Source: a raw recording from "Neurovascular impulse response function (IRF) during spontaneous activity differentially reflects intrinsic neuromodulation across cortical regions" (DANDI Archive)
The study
The authors image the dorsal cortex of awake, head-fixed mice with a wide-field microscope during spontaneous activity, and ask whether the coupling between neuronal activity and blood vessels depends on neuromodulation and arousal, and how it differs across cortical regions.

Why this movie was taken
It is one of many runs, not chosen for what it shows, and may be uneventful. Male Thy1-jRGECO1a mouse, no stimulus. Four simultaneous panels show the same field (one of two imaged hemispheres, front up, midline at left), brighter meaning more; left to right: neuronal calcium (jRGECO1a dF/F), norepinephrine (GRAB-NE dF/F), total hemoglobin change (blood volume), deoxyhemoglobin change. Grey scales are linear but differ between panels: -3.8 to +14.0%, -4.7 to +3.0%, -3.1 to +9.7 uM, -9.6 to +4.4 uM. Clip 0 to 37.4 s, 188 frames, about 0.2 s apart, each averaging two raw frames; lightly smoothed, masked in black. Single cells are not resolved; scale not recorded. Vessel outlines or dimming in panels 1-2 can be artefacts. Recorded pupil diameter (fraction of eye; run median 0.29): 0.28 at the start, 0.48 at 6-9 s, 0.27 at 22.5-25.5 s, 0.39 at 31.5-33 s.

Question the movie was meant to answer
How do calcium, norepinephrine and the two hemoglobin signals vary over time and across the cortex, and how do they relate to one another and to pupil size?

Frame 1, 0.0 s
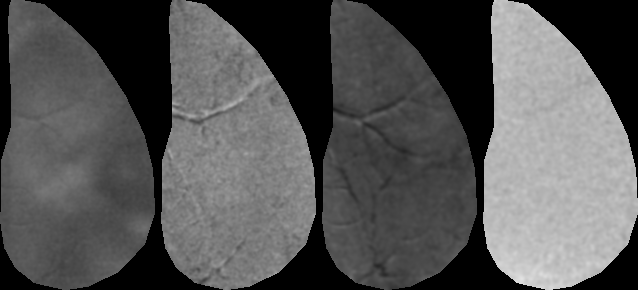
The dorsal cortex here is a coupled system of neurons, a neuromodulatory supply and blood vessels. Thy1-driven jRGECO1a reports calcium mainly in excitatory pyramidal cells, pooled over many cells and their neuropil. GRAB-NE reports extracellular norepinephrine, released by widely branching locus coeruleus axons whose firing usually rises with arousal, as does pupil size. From other work, active neurons, interneurons and astrocytes signal arterioles to dilate within about a second or two; total hemoglobin then rises and the inflow of oxygenated blood washes out deoxyhemoglobin. Norepinephrine can oppose this by contracting vascular smooth muscle and pericytes (PMC12516802), so the same calcium signal might yield different blood responses at different arousal levels. With no stimulus, spontaneous fluctuations test that coupling.

The cortex starts near baseline, with the pupil (0.28) close to its run median. Pyramidal populations are modestly and unevenly active: calcium is slightly higher in a diffuse medial-to-central posterior patch and a small posterolateral spot, and lower in the lateral cortex between. Norepinephrine is nearly uniform and about 1% below its reference level; the bright-edged branching line is a surface vessel, probably an artefact of motion or absorption. Blood volume and deoxyhemoglobin are both even and near zero change, so no regional hyperemia yet matches the calcium patch.

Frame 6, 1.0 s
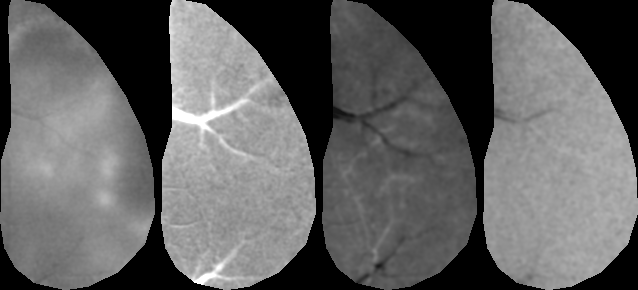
Pyramidal populations fire in brief, shifting bursts, and an early blood response may be starting. Calcium swelled across the central cortex, peaking in its medial-posterior part at 0.4 s, and eased by 0.8 s. By 1.0 s it was up again over a wider area, with compact spots laterally and a medial one, probably separate cortical areas joining in, perhaps sensory ones.

The norepinephrine signal climbs steadily from the first frame, by a little over 1% in one second, and somewhat more toward the front. Blood volume is not falling, so unmasking from absorption cannot explain the climb; a locus coeruleus burst is possible. The intense vessel signal at 1.0 s shows that absorption or motion still contaminates this channel, so later frames must confirm it.

Deoxyhemoglobin drops across the field from 0.8 s, most on the medial side, while total hemoglobin rises only slightly, mainly along thin posterior branches that may be dilating arterioles. Washout following the 0.4 s calcium burst is plausible, but the drop is abrupt and far broader than the calcium spots, suggesting a shared vascular drive or partly motion.

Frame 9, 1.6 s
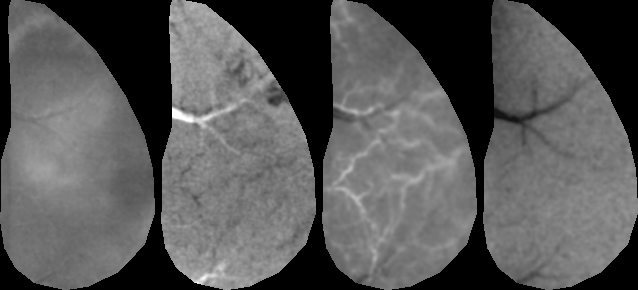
The arterial network is now dilating in earnest. Total hemoglobin climbs steadily along thin, winding, interconnected branches, likely pial arterioles, and more weakly in the tissue between them. The rise begins roughly 0.6 to 1 s after the first calcium burst, as expected for neurovascular coupling. It soon reaches branches well beyond the active patches, including frontal ones, consistent with a shared drive or dilation conducted along vessel walls.

Pyramidal activity meanwhile eases and loses its focal pattern: the lateral spots weaken most, the medial-posterior patch peaks near 1.2 to 1.4 s, and by 1.6 s a diffuse but still raised level is left over medial and central cortex.

Deoxyhemoglobin keeps falling after its first drop, pauses at 1.4 s and falls again at 1.6 s, mostly frontomedially and along the large vein. A decline sustained over several frames, deepening as the arterioles fill, is better explained by washout than by motion, and it starts while total hemoglobin has barely risen, as faster flow would predict.

The norepinephrine rise is not sustained: it drops at 1.4 s with relief-like vessel edges that suggest movement, and rising blood absorption could lower it too. A locus coeruleus burst remains unconfirmed.

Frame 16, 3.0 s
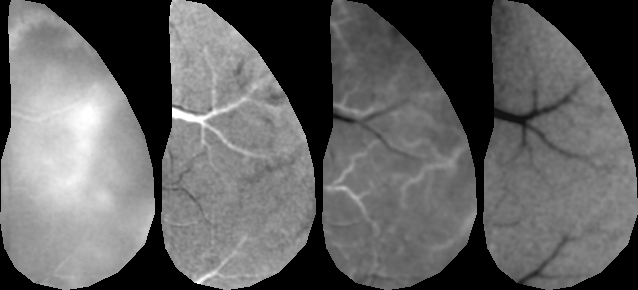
Pyramidal populations now fire in a much larger, coordinated burst. After smaller activity in the medial-posterior patch and lateral spots, calcium jumps at 2.6 s, strongest posterolaterally. It spreads over the central cortex by 2.8 s, and by 3.0 s peaks along a front-to-back band in anterolateral central cortex as the posterolateral focus fades. This probably reflects successive recruitment of sensory and sensorimotor areas, perhaps with movement or rising arousal; the recorded pupil is already widening, averaging 0.36 from 1.5 to 3 s. The front lags.

The blood supply follows the earlier bursts. Arteriolar branches stay dilated until about 2.4 s, then total hemoglobin falls, most clearly frontally, even as calcium climbs. That fits the lag of vascular responses, though active constriction is possible.

The large veins, including a posterior one, lose deoxyhemoglobin until about 2.6 s and then hold, while tissue stays about 4 uM below its starting level: oxygen-rich blood is draining downstream of the dilated arterioles.

Norepinephrine signal is low while the arterioles are full and starts to lift at 2.8 to 3.0 s as they empty. Absorption and shifting vessel edges prevent reading this as release yet.

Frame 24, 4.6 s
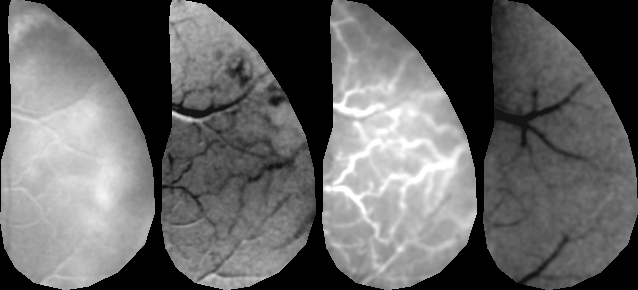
The arteriolar network now mounts its main hyperemic response to the large calcium burst. Total hemoglobin rises from about 3.6 s and steeply from 4.2 s, in the winding arteriolar branches and in the tissue between them. That is roughly 1 to 2 s after calcium jumped, consistent with neurovascular coupling. The weaker frontal response matches weaker frontal calcium. Deoxyhemoglobin partly recovers at 3.6 to 4.0 s, after the earlier dilation faded, then drops again across tissue and veins at 4.4 to 4.6 s, as expected if oxygenated inflow exceeds consumption.

Pyramidal activity peaks at 3.2 to 3.4 s, first posterolaterally and then medially, and afterwards eases only slightly. It holds near 7 to 8% over the field, so this is sustained drive rather than a brief burst.

Norepinephrine signal rises broadly at 3.2 to 3.6 s, by more than the small prior loss of blood volume can account for, with the front highest. Release is therefore likely, during a pupil dilation already under way (0.42 from 3 to 4.5 s), though motion may contribute. Its later fall, deepest along the filling arterioles, is probably largely hemoglobin absorption rather than clearance.

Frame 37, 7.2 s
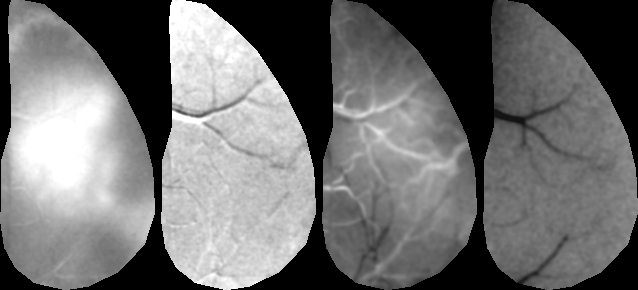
The cortex is in an aroused state of sustained pyramidal drive, in which calcium and blood volume come to move in opposite directions. Hyperemia peaks near 5.0 s, just after a brief medial-central calcium burst, then subsides. Calcium never falls below about 6% over the field, builds again from 6.4 s, and by 7.2 s is intense across central cortex, while the far front and posterior edge stay low.

GRAB-NE climbs from about 5.4 s as the vessels empty, fastest after 6.4 s, nearly everywhere and highest frontally. Falling hemoglobin absorption accounts for much of this rise and for part of the frontal excess, since the front holds less blood. Yet the signal ends about 2.5% above its starting level with more blood present than at the start, so norepinephrine has very likely risen. This fits diffuse locus coeruleus release during the recorded pupil dilation (0.48).

The winding arterioles lose blood volume first, and some posterior branches turn darker than surrounding tissue, suggesting constriction. Blood remains along the venous tree, whose deoxyhemoglobin is still low, consistent with oxygen-rich drainage; tissue deoxyhemoglobin partly recovers after 5.4 s. Norepinephrine may drive this constriction, but ordinary recovery also contributes, and the response to the latest calcium rise may simply lag.

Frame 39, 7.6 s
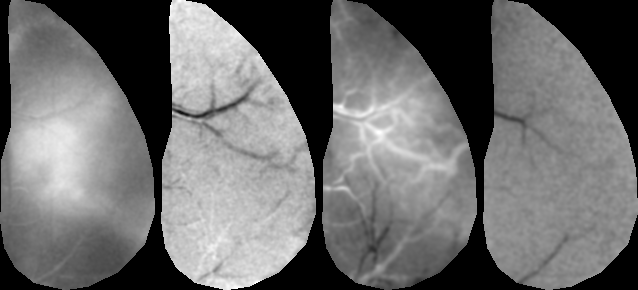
The pyramidal burst is ending while norepinephrine stays high, so the raised neuromodulatory tone outlasts this burst. Calcium shrinks slightly by 7.4 s, then falls sharply by 7.6 s. The anterolateral part fades most, leaving a medial-central remnant. The speed suggests synchronized firing stopped, with the indicator's own decay setting part of the slope. Norepinephrine stays nearly uniform, dipping slightly at the front, consistent with release and clearance being slower than cortical bursts.

Central arterioles may be starting to refill: at 7.6 s total hemoglobin rises along the winding branches beside the large vein and in nearby tissue, about 1 s after calcium began building. This supports a lagging response to the latest burst despite high norepinephrine, while the posterior branches stay low, so any constriction is regional. Deoxyhemoglobin rises in veins and tissue, as expected if the earlier washout is wearing off and active neurons consume oxygen. Vessel edges change abruptly at 7.6 s, however, so motion may contribute to both hemoglobin changes.

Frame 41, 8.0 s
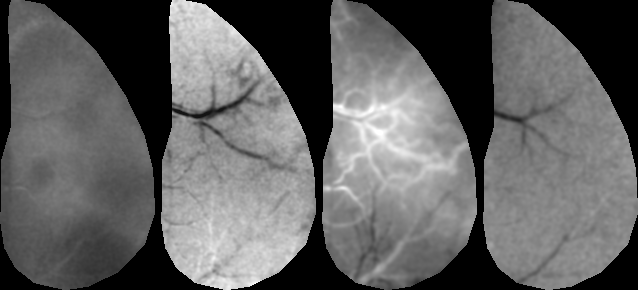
The pyramidal burst is over, and the blood response to it is still growing. Within 0.4 s calcium collapses from the intense medial-central remnant to a weak, nearly even level just above baseline. A small round medial patch, already weaker at 7.6 s, and a broader lateral zone end lowest, perhaps because separate cortical areas fall silent on their own schedules.

The central arterioles keep filling: total hemoglobin climbs along the winding branches and in the tissue between them, and the dark posterior branches fade. Dilation while calcium falls fits the usual vascular lag and strengthens the lagging-response reading; high norepinephrine has not prevented it.

Deoxyhemoglobin falls again in the frontal vein and more of its tributaries, so the rise I noted at 7.6 s was not sustained; fresh washout is likely starting.

GRAB-NE drops to near zero as the vessels fill, most over central cortex, and partly recovers by 8.0 s. Absorption and motion probably explain this better than clearance: the signal is about 1% brighter than at 4.2 s, when blood volume was similar, so norepinephrine itself probably remains raised.

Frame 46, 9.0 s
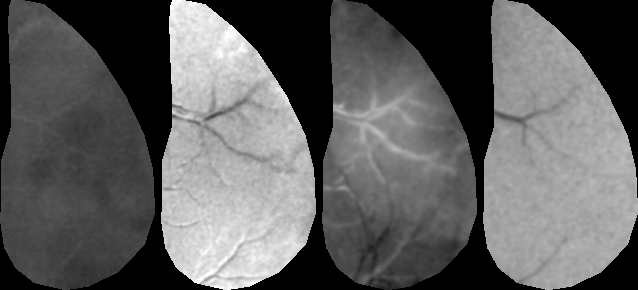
The blood response to the last burst has peaked and is being withdrawn quickly while noradrenergic tone stays high. Total hemoglobin holds until about 8.2 s, then falls. The thin winding arterioles fade first and the posterior branches turn dark again, while the venous tree keeps more blood, much as at 7.2 s. That order suggests arterioles narrowing while blood still drains downstream. The frontal and posterolateral tissue becomes palest in blood volume.

Pyramidal calcium sinks further to a nearly even, near-baseline level with no new burst, so waning neuronal drive could explain much of the decline. Norepinephrine may also hasten it, since this hyperemia lasted only about a second, but one episode cannot separate the two.

Tissue deoxyhemoglobin climbs back toward baseline as washout wears off; the frontal vein stays low but lightens by 9.0 s, consistent with delayed drainage.

Norepinephrine dips at 8.2 s, when hemoglobin is near its peak, then rises to 9.0 s, highest frontally. Unmasking by falling absorption probably contributes, but with blood volume mostly still at or above baseline, the high level supports real release.

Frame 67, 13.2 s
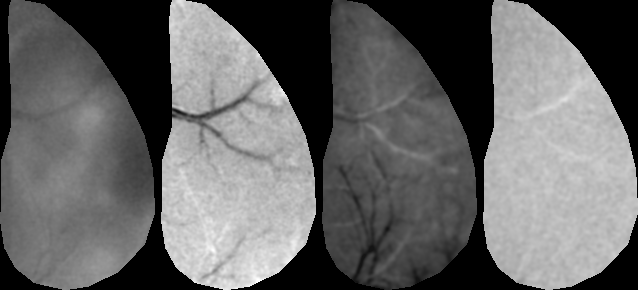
The cortex spends about three and a half seconds in a quiet, constricted state, then pyramidal populations fire together again. Calcium stays near or slightly below baseline, with only weak, brief local activity posterolaterally (10.4 s), at the lateral edge (11.8 s) and frontally (12.4 s). By 13.2 s it rises across medial, central and posterior cortex, with an anterolateral focus, while a lateral zone stays low. No blood response has followed yet, as expected from the earlier lags.

Blood volume drops further by 9.6 s, then settles near baseline. The posterior branches, probably arterioles, stay below it, strengthening the case for regional constriction, although low neuronal drive or a post-hyperemic undershoot could contribute.

By 9.6 s the large veins switch from low to raised deoxyhemoglobin, and tissue sits slightly above baseline. Reduced inflow with continuing oxygen use would explain this; the venous excess fades by 13.2 s.

Norepinephrine signal peaks near 9.4 s and then declines by about two thirds to 13 s. Blood volume is flat over this span, so absorption cannot explain it; this is the clearest sign in the clip of gradual clearance or reduced release, and it runs alongside a slowly narrowing, still wide pupil (0.47 to 0.42).

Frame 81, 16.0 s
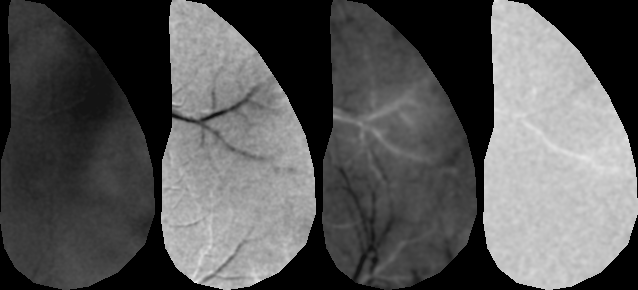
The cortex now shows its clearest regional coupling so far: a focal pyramidal burst is followed by a blood response in the same area. Calcium concentrates anterolaterally at 13.6 to 14.4 s, reaching about 8% there, with weaker medial-posterior patches. It fades by 14.6 s and falls below baseline, lowest in that same anterolateral area at 16.0 s. Blood volume there is falling by then, so rising absorption cannot easily explain the dip; a quiet period after the burst is more likely.

Total hemoglobin builds around the anterolateral focus from 13.6 s, peaks near 14.6 to 15.0 s and then subsides, about a second behind calcium. Posterior branches refill only briefly, to about baseline, so local neuronal drive overlies a regionally uneven vascular tone.

Deoxyhemoglobin falls across the field from 13.8 s, is lowest at 14.0 to 14.2 s and then recovers and overshoots, with a venous tributary raised by 16.0 s. The washout covers even the far front, where volume hardly changes, and precedes the local volume peak, so flow probably rose over a wider area than the volume focus shows.

Norepinephrine signal has drifted down close to zero as the pupil narrows (0.36 from 15 s). Its anterolateral dip at 15.0 to 15.6 s coincides with the hyperemia, so absorption probably explains that part.

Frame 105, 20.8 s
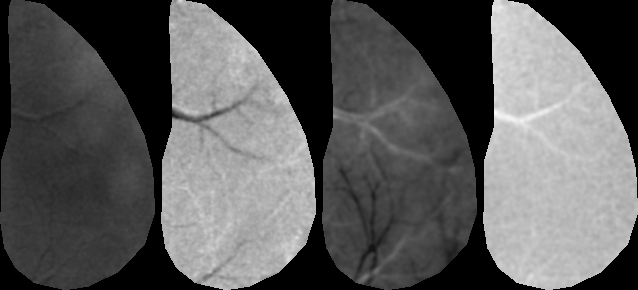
The cortex alternates between short pyramidal bursts and quiet, with small blood responses following on a background of low posterior arteriolar volume. Calcium sinks below baseline until 17.0 s, rises modestly over posterior and central cortex at 17.2 to 17.8 s, sparing the lateral edge, and the central area falls below baseline again by 19.2 s. The anterolateral focus seen at 13.6 s fires again at 20.0 s, with a faint medial-posterior spot, then fades.

About 0.8 s after the broad burst, tissue blood volume rises, posterior branches partly refill and deoxyhemoglobin drops across the field, erasing the venous excess. All three reverse by 19.2 s, and the veins are rich in deoxyhemoglobin again at 20.0 s. A weaker, similar response starts at 20.2 to 20.4 s, most clearly as a deoxyhemoglobin fall of more than 1 uM by 20.8 s. The deoxyhemoglobin peaks probably combine reduced inflow with continuing oxygen use.

GRAB-NE dips at 18.4 s during the hyperemia, probably from absorption, then recovers as blood volume falls below baseline. It is lower than during dilation, yet the posterior branches remain depleted, so high norepinephrine alone does not explain their state.

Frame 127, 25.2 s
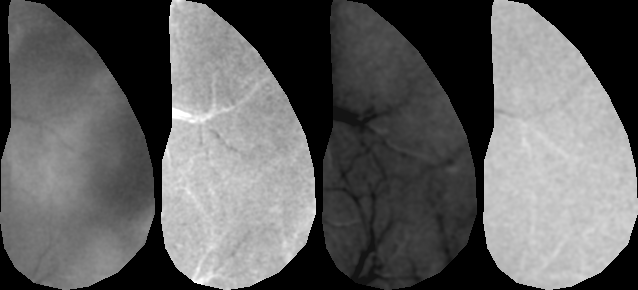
Pyramidal populations break a quiet spell with a broad burst while the recorded pupil is small (0.27), so coordinated activity across areas does not require the dilated-pupil state of 7.2 s. It is weaker, though: about 6% medially and 3% over the field, less than half of that earlier burst. Central calcium sinks to a low at 22.2 s, with only weak lateral and frontal activity to 23.8 s. By 25.2 s it is high across medial-central cortex and raised posterolaterally, while a lateral zone stays low.

Before the burst, the weak hyperemia of 20.8 s fades by 21.6 s and posterior and lateral arterioles lose volume, most at 23.0 s. Deoxyhemoglobin climbs across tissue and veins to a plateau at 23.0 to 23.8 s, as expected if oxygen use outpaces inflow, then falls from 24.4 s with slight refilling, probably after the weak activity.

At 25.2 s the large frontal vein abruptly loses total and deoxyhemoglobin while GRAB-NE brightens along it, with no tissue hyperemia yet. Motion could contribute, but other work reports early emptying of draining veins at movement onset (PMC11931294). Norepinephrine shows no clear trend; its anterolateral patch at 21.6 to 23.8 s overlies low blood volume, so reduced absorption probably explains it.

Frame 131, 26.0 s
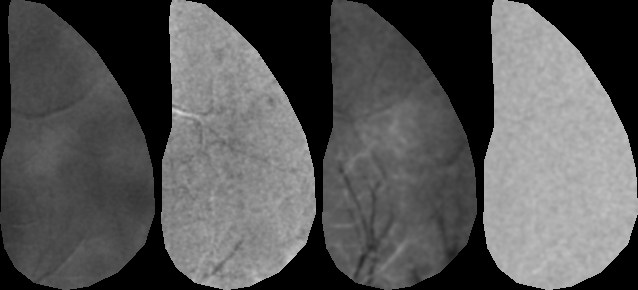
The pyramidal burst ends abruptly and its blood response begins. Calcium stays high to 25.6 s, when it sharpens into a medial-central focus, then halves by 25.8 s and is near baseline by 26.0 s, so firing probably stopped almost together across areas.

Total hemoglobin starts rising at 25.6 to 25.8 s, first in central tissue and by 26.0 s along winding central arterioles and thin posterior branches. Deoxyhemoglobin, already declining since about 24 s, passes below zero at 25.8 to 26.0 s and venous contrast fades; the burst's washout thus adds to an earlier recovery. The volume response begins within about half a second of the burst, with the recorded pupil small shortly before.

The thicker posterior tree starts from the lowest volume and still looks dark beside filling branches, but it is filling in step with the central arterioles and shows no deoxyhemoglobin contrast, as arterioles rather than veins would.

GRAB-NE peaks at 25.4 s and drops broadly by 26.0 s as blood volume rises. Its bright frontal vein fades as that vein refills, so absorption probably explains much of both, though reduced norepinephrine remains possible.

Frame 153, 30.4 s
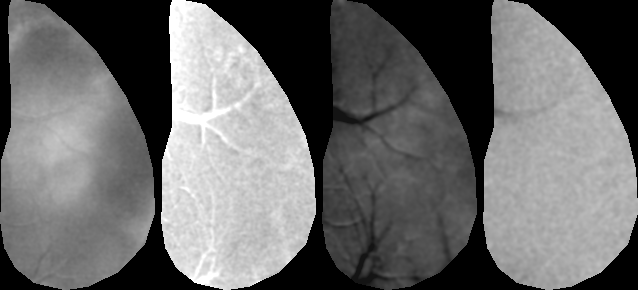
The cortex passes through a series of modest pyramidal bursts and then builds toward a larger one while blood volume is low. The hyperemia from the 25.2 s burst fills winding central arterioles by 26.8 s, lingers there at 27.4 s and has largely gone by 28.2 s. Calcium recovers to about 2% at 26.4 to 27.0 s, is low at 27.4 to 28.0 s, and rises again medial-centrally and posterolaterally at 28.4 s. From 29.6 s it climbs steadily; by 29.8 s it spans central cortex with a lateral strip, and by 30.4 s it reaches frontally while the lateral zone weakens.

GRAB-NE steps up at 28.2 s, together with the calcium rise and as blood volume falls to a brief low at 28.4 s. Reduced absorption explains part of this step. A smaller excess persists to 30.2 s with blood volume back near baseline, so a modest norepinephrine rise is plausible, after the recorded pupil began widening (0.32 from 25.5 s).

Deoxyhemoglobin rises briefly to a peak at 28.8 s, notably in veins, as inflow wanes. The blood response to the latest activity may still be lagging. At 28.4 and 30.4 s the frontal vein loses total hemoglobin with GRAB-NE bright along it, as at 25.2 s; emptying or motion could explain both, and the 30.4 s norepinephrine peak cannot be taken at face value.

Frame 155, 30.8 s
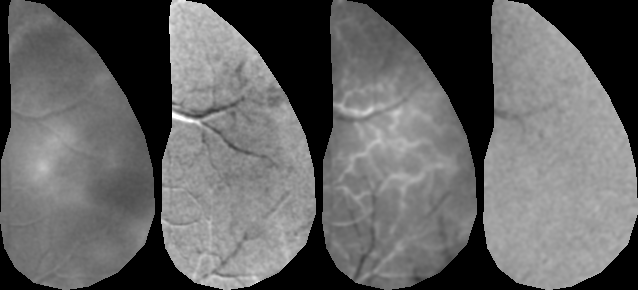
The arteriolar network dilates strongly across central cortex, so the blood response to the latest burst was lagging, and the aroused state suggested by the widening pupil has not blocked it. Total hemoglobin rises faintly along winding branches at 30.6 s, then steeply by 30.8 s in those branches and the tissue between them, reaching beyond the remaining calcium focus, while the far front responds least. Deoxyhemoglobin falls much less than total hemoglobin rises, so the added blood is mostly oxygenated, as arteriolar filling predicts; broad washout has yet to develop.

Pyramidal activity contracts as the vessels fill. The broad band breaks into a medial-central focus and a small lateral patch at 30.6 s, while the anterolateral part fades, leaving mainly the medial-central focus by 30.8 s, with the lateral zone lower still.

GRAB-NE drops sharply, already at 30.6 s and before most of the filling, then darkens along vessels. Paired bright and dark edges at the refilling frontal vein suggest motion as well as absorption, so the 30.4 s peak probably overstated norepinephrine; this fall cannot be read as clearance.

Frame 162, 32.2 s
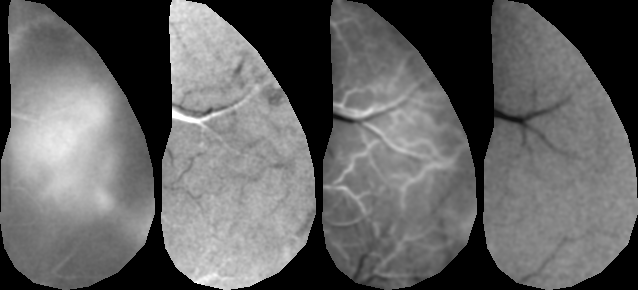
Pyramidal populations fire two broad bursts in quick succession, and the vessels are already giving back volume from the earlier hyperemia as the second builds. Calcium expands from the medial-central focus, recruits a lateral front-to-back band at 31.2 s and drops by about a third by 31.4 to 31.6 s without reaching baseline. It then rebuilds with a compact posterolateral spot and an anterolateral patch, becoming intense across central cortex by 32.2 s while the lateral edge stays low.

Arterioles and central tissue are fullest at 31.2 to 31.6 s. Tissue volume then falls fastest, though the arterioles remain visibly filled. This opposition resembles 7.2 s: vascular lag may suffice, with noradrenergic constriction possible. Deoxyhemoglobin falls steadily, first in the frontal vein and its tributaries and then in tissue, as washout trails filling.

GRAB-NE darkens over the filling anterolateral vessels until 31.6 s, then recovers as they empty, so absorption probably dominates that swing. Around 32 s it is nevertheless almost 1% brighter than at 2 s, when blood volume was similar. That supports a modestly raised norepinephrine level, consistent with the recorded wider pupil, although single bright frames such as 32.2 s lie within this channel's flicker.

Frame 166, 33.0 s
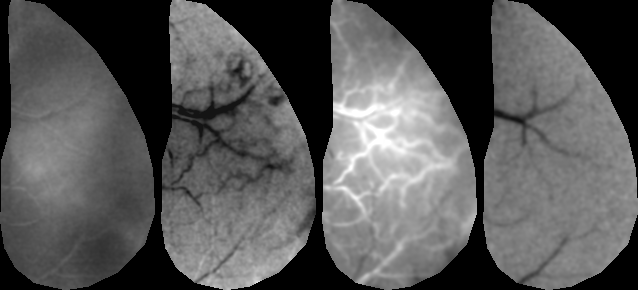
The central arteriolar network mounts one of the fullest responses of the clip, though the recorded pupil is still wide (0.39). Whatever noradrenergic tone accompanies this arousal has not prevented strong coupling, and the falling volume at 32.2 s is best read as lag between two responses. Total hemoglobin turns upward at 32.6 s, then climbs steeply through 33.0 s in the winding branches and the tissue between them, probably building on residual dilation. The front and posterolateral edge fill least.

Pyramidal activity peaks medial-centrally at 32.4 to 32.6 s, weakens by 32.8 s and collapses by 33.0 s to a small medial-central remnant, so volume again rises as calcium falls.

Tissue deoxyhemoglobin rises slightly to 32.8 s, so new tissue washout is barely beginning. A large posterior vessel gains total but loses deoxyhemoglobin, suggesting a vein receiving oxygen-rich blood.

GRAB-NE darkens along the filling vessels at 32.8 s and the frontal vein flips from bright to dark; absorption, with some motion, is the main explanation. The field signal also ends somewhat below its level at 4.2 s for similar blood volume, so norepinephrine may be lower here than in the first aroused episode.

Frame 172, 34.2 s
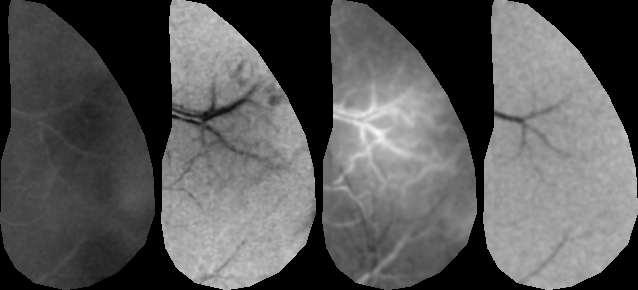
The blood response is being withdrawn after one more pyramidal burst. Calcium rebounds from the 33.0 s remnant to about 3% over the field, peaking medial-centrally at 33.2 to 33.4 s. It then collapses by 33.8 s and drops below baseline anterolaterally by 34.2 s, a likely post-burst silence since blood volume there is falling.

Total hemoglobin is highest at 33.0 to 33.6 s, then falls quickly. Posterior branches and tissue empty first, while central vessels and the tissue around them stay fuller. No separate peak has followed the 33.2 s burst; its response may merely be slowing the central decline, or dilation may be near its limit. Noradrenergic constriction could speed the withdrawal, but this cannot separate it from fading drive.

Tissue deoxyhemoglobin dips at 33.2 s, then climbs toward baseline, while the frontal vein stays low, as delayed oxygen-rich drainage predicts.

GRAB-NE stays low through 34.0 s and jumps for one frame at 34.2 s, as the vessels empty. With similar blood volume at 8.0 s it was well over 1% brighter, so norepinephrine is probably lower now than in the first aroused episode, and sustained elevation cannot be claimed.

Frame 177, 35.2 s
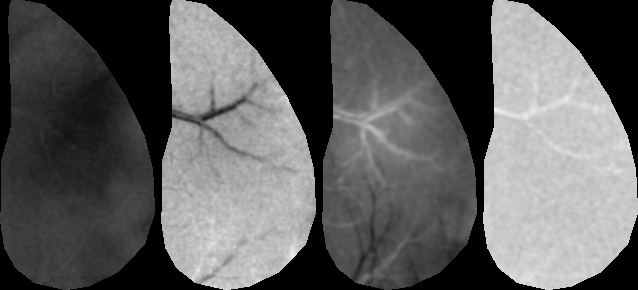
The cortex returns to a quiet, constricting state, and the large hyperemia unwinds in the same order as after 9.0 s. Pyramidal populations fire only a faint lateral burst at 34.4 s, then calcium sinks across central and anterolateral cortex, well below baseline by 35.2 s. Hemoglobin is falling there too, so absorption cannot explain the dip; synchronized silence is more likely.

Winding central arterioles and tissue lose volume steadily, while the large frontal venous tree stays fuller. The frontal vein switches from low to raised deoxyhemoglobin within about a second, and tissue rises above baseline, as expected when inflow wanes and oxygen use continues. The posterior tree darkens in total hemoglobin without matching deoxyhemoglobin contrast, which favors narrowing arterioles.

GRAB-NE flickers and recovers toward zero as the vessels empty, so unmasking explains most of its rise. At a similar stage of emptying at 9.0 s it stood about 1% higher. Waning neuronal drive is therefore the better-supported cause of this withdrawal; noradrenergic constriction is neither needed nor excluded.

